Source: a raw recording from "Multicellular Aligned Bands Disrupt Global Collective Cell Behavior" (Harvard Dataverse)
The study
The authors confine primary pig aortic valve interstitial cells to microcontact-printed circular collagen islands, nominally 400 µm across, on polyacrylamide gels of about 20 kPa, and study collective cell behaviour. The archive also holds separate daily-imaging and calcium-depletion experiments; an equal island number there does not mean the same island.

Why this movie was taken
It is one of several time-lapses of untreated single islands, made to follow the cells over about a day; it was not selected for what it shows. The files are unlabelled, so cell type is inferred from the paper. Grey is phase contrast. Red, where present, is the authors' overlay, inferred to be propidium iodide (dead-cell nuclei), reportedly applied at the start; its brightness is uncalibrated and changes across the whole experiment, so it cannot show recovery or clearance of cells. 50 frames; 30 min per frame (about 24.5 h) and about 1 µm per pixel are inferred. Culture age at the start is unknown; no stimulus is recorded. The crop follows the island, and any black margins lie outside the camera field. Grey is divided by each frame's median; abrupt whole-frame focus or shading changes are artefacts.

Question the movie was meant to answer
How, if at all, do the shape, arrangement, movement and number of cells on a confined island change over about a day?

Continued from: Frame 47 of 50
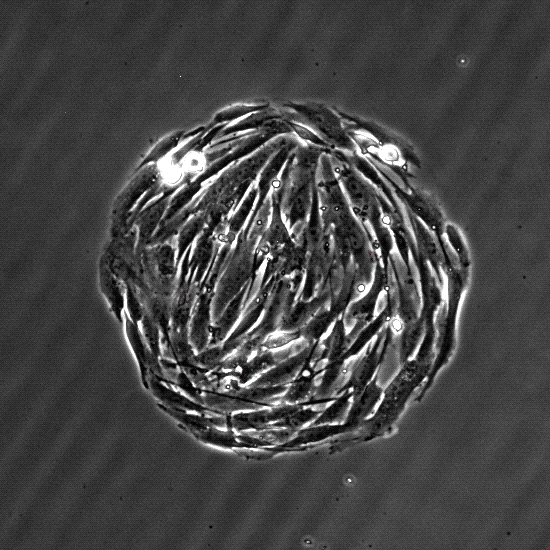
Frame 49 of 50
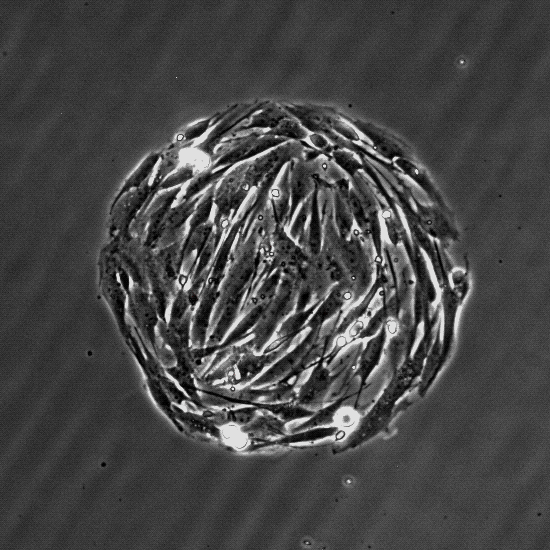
Division moves on to the lower rim as the upper pairs resolve. The upper-right rounded pair gives way to slender rim cells within half an hour, supporting mitosis and respreading. At the upper left, the two touching bodies stay round for half an hour, then shrink to one irregular bright mass beside flatter cells; one has probably respread, but whether they were sisters remains unclear. A lower-left rim cell rounds with a dark inclusion, then becomes a tight doublet, strong evidence of mitosis. A lower-right rim cell rounds in the last half hour, probably entering it.

Right of centre, a broad, thin cell becomes exposed or spreads in the first half hour as long fan cells shorten toward the apex. Below it, cells align diagonally, so the fan now covers less of the interior, probably through local retraction and realignment.

The short right-rim cell slides farther clockwise, then contracts into a bulging body with thin tethers, perhaps rounding for mitosis or losing adhesion.

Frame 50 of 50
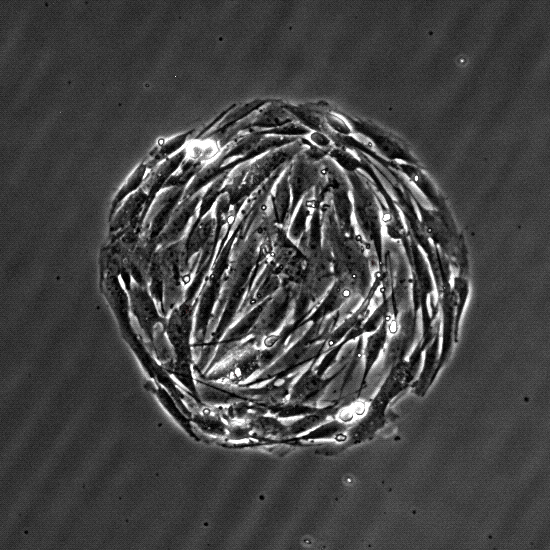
The movie ends with cells still dividing. The lower-right rim cell, round with a dark centre half an hour ago, is now a tight doublet, confirming mitosis. The lower-left doublet has already given way to flatter cells, probably respreading daughters. At the upper left, the irregular bright mass has become two round bodies, so it was more likely a second cell entering division than the shrinking remnant I described.

The bulging right-rim cell is replaced by a slender, dark cell lying along the edge, which favours respreading over lasting adhesion loss; no doublet shows. Farther down, the lower-right margin opens a sharper notch, probably by local retraction.

Over the day, then, this island keeps its roughly circular outline and circumferential rim, while interior cells pass from crossing one another to lying largely parallel, a lasting change built from many local pulls and respreadings. Repeated divisions probably add cells, but overlapping outlines and an unreliable death marker leave the net change unmeasured.

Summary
Valve interstitial cells hold a collagen disc by their adhesions, pull on it and on one another, and divide within the sheet. At 0 h the rim is already circumferential while interior cells cross in several directions. By 6 h many upper interior cells converge in a fan beneath the rim; it later shifts and narrows but persists, and interior alignment rises from about 0.25 to 0.7 (0 random, 1 parallel). Cells round, split and flatten back among neighbours throughout, usually within about an hour, with busier spells near 8, 13–14.5, 18.5 and 22–24.5 h. Bare collagen widens to a peak near 14 h, although sharper focus from 12.5 h exaggerates the start. A long cell loses its anchorage near 14.5 h, yet spreading cells narrow or close several openings by 17 h. Contraction and adhesion therefore probably trade places locally, and the rim likewise notches and refills. Six propidium iodide-marked sites are present at the start; the faint marker that returns later fits those same bodies, but so weak an overlay could miss new deaths. At 24.5 h cells are still dividing.

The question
This movie answers the question partly. Island shape changes little: the outline stays roughly circular with shifting notches, and covered area rises about 5% by 10.5 h, then holds (frames 1, 22, 50). Arrangement changes clearly inside, from crossing cells to a fan and long strands beneath a lasting circumferential rim (frames 1, 17, 40, 50). Movement is mostly local, but the rim also streams: much of it slips counterclockwise by several degrees over the first 6 h, most at the upper left, while marked bodies inside tend clockwise; from about 21 h the right and lower-right rim slides clockwise (frames 1–13, 43–49). The island never turns as one disc, and half-hour intervals prevent tracking most cells. Number is unresolved: divisions are convincing (frames 13–19, 35, 38, 50) and probably add cells, but overlapping outlines, changing focus and an unreliable death marker hide the net change. One untreated island cannot show what is typical or what causes it.

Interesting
1. Interior cells form a fan meeting the rim at an acute apex, with strands also converging at the lower left by frame 40. This could reflect orientational defects, which models of spindle-shaped cells forced to align along a disc's edge require [PMC8767198]. Another untreated island in the archive (4-1) shows a similar convergence at its rim, while a sparser one (3-2) keeps open gaps instead. Moderately sure of the pattern, unsure of the cause. Map orientation across many islands and shapes; measure traction at the apex.

2. Daughters often separate along the mother's former axis or the rim (frames 13, 23, 38), perhaps preserving alignment through division. Moderately sure; the clearest examples may bias this. Label chromatin and membranes, image every few minutes, and compare spindle angles with neighbours' orientation.

3. Gaps open, then are re-covered (frames 26–35), suggesting that contraction and spreading balance locally. Confident that gaps change, less so about the mechanism. Combine labelled actin and adhesions with traction microscopy, then inhibit myosin mildly: fewer openings would support contractile retraction, whereas blocking Arp2/3-driven protrusion should slow closure.

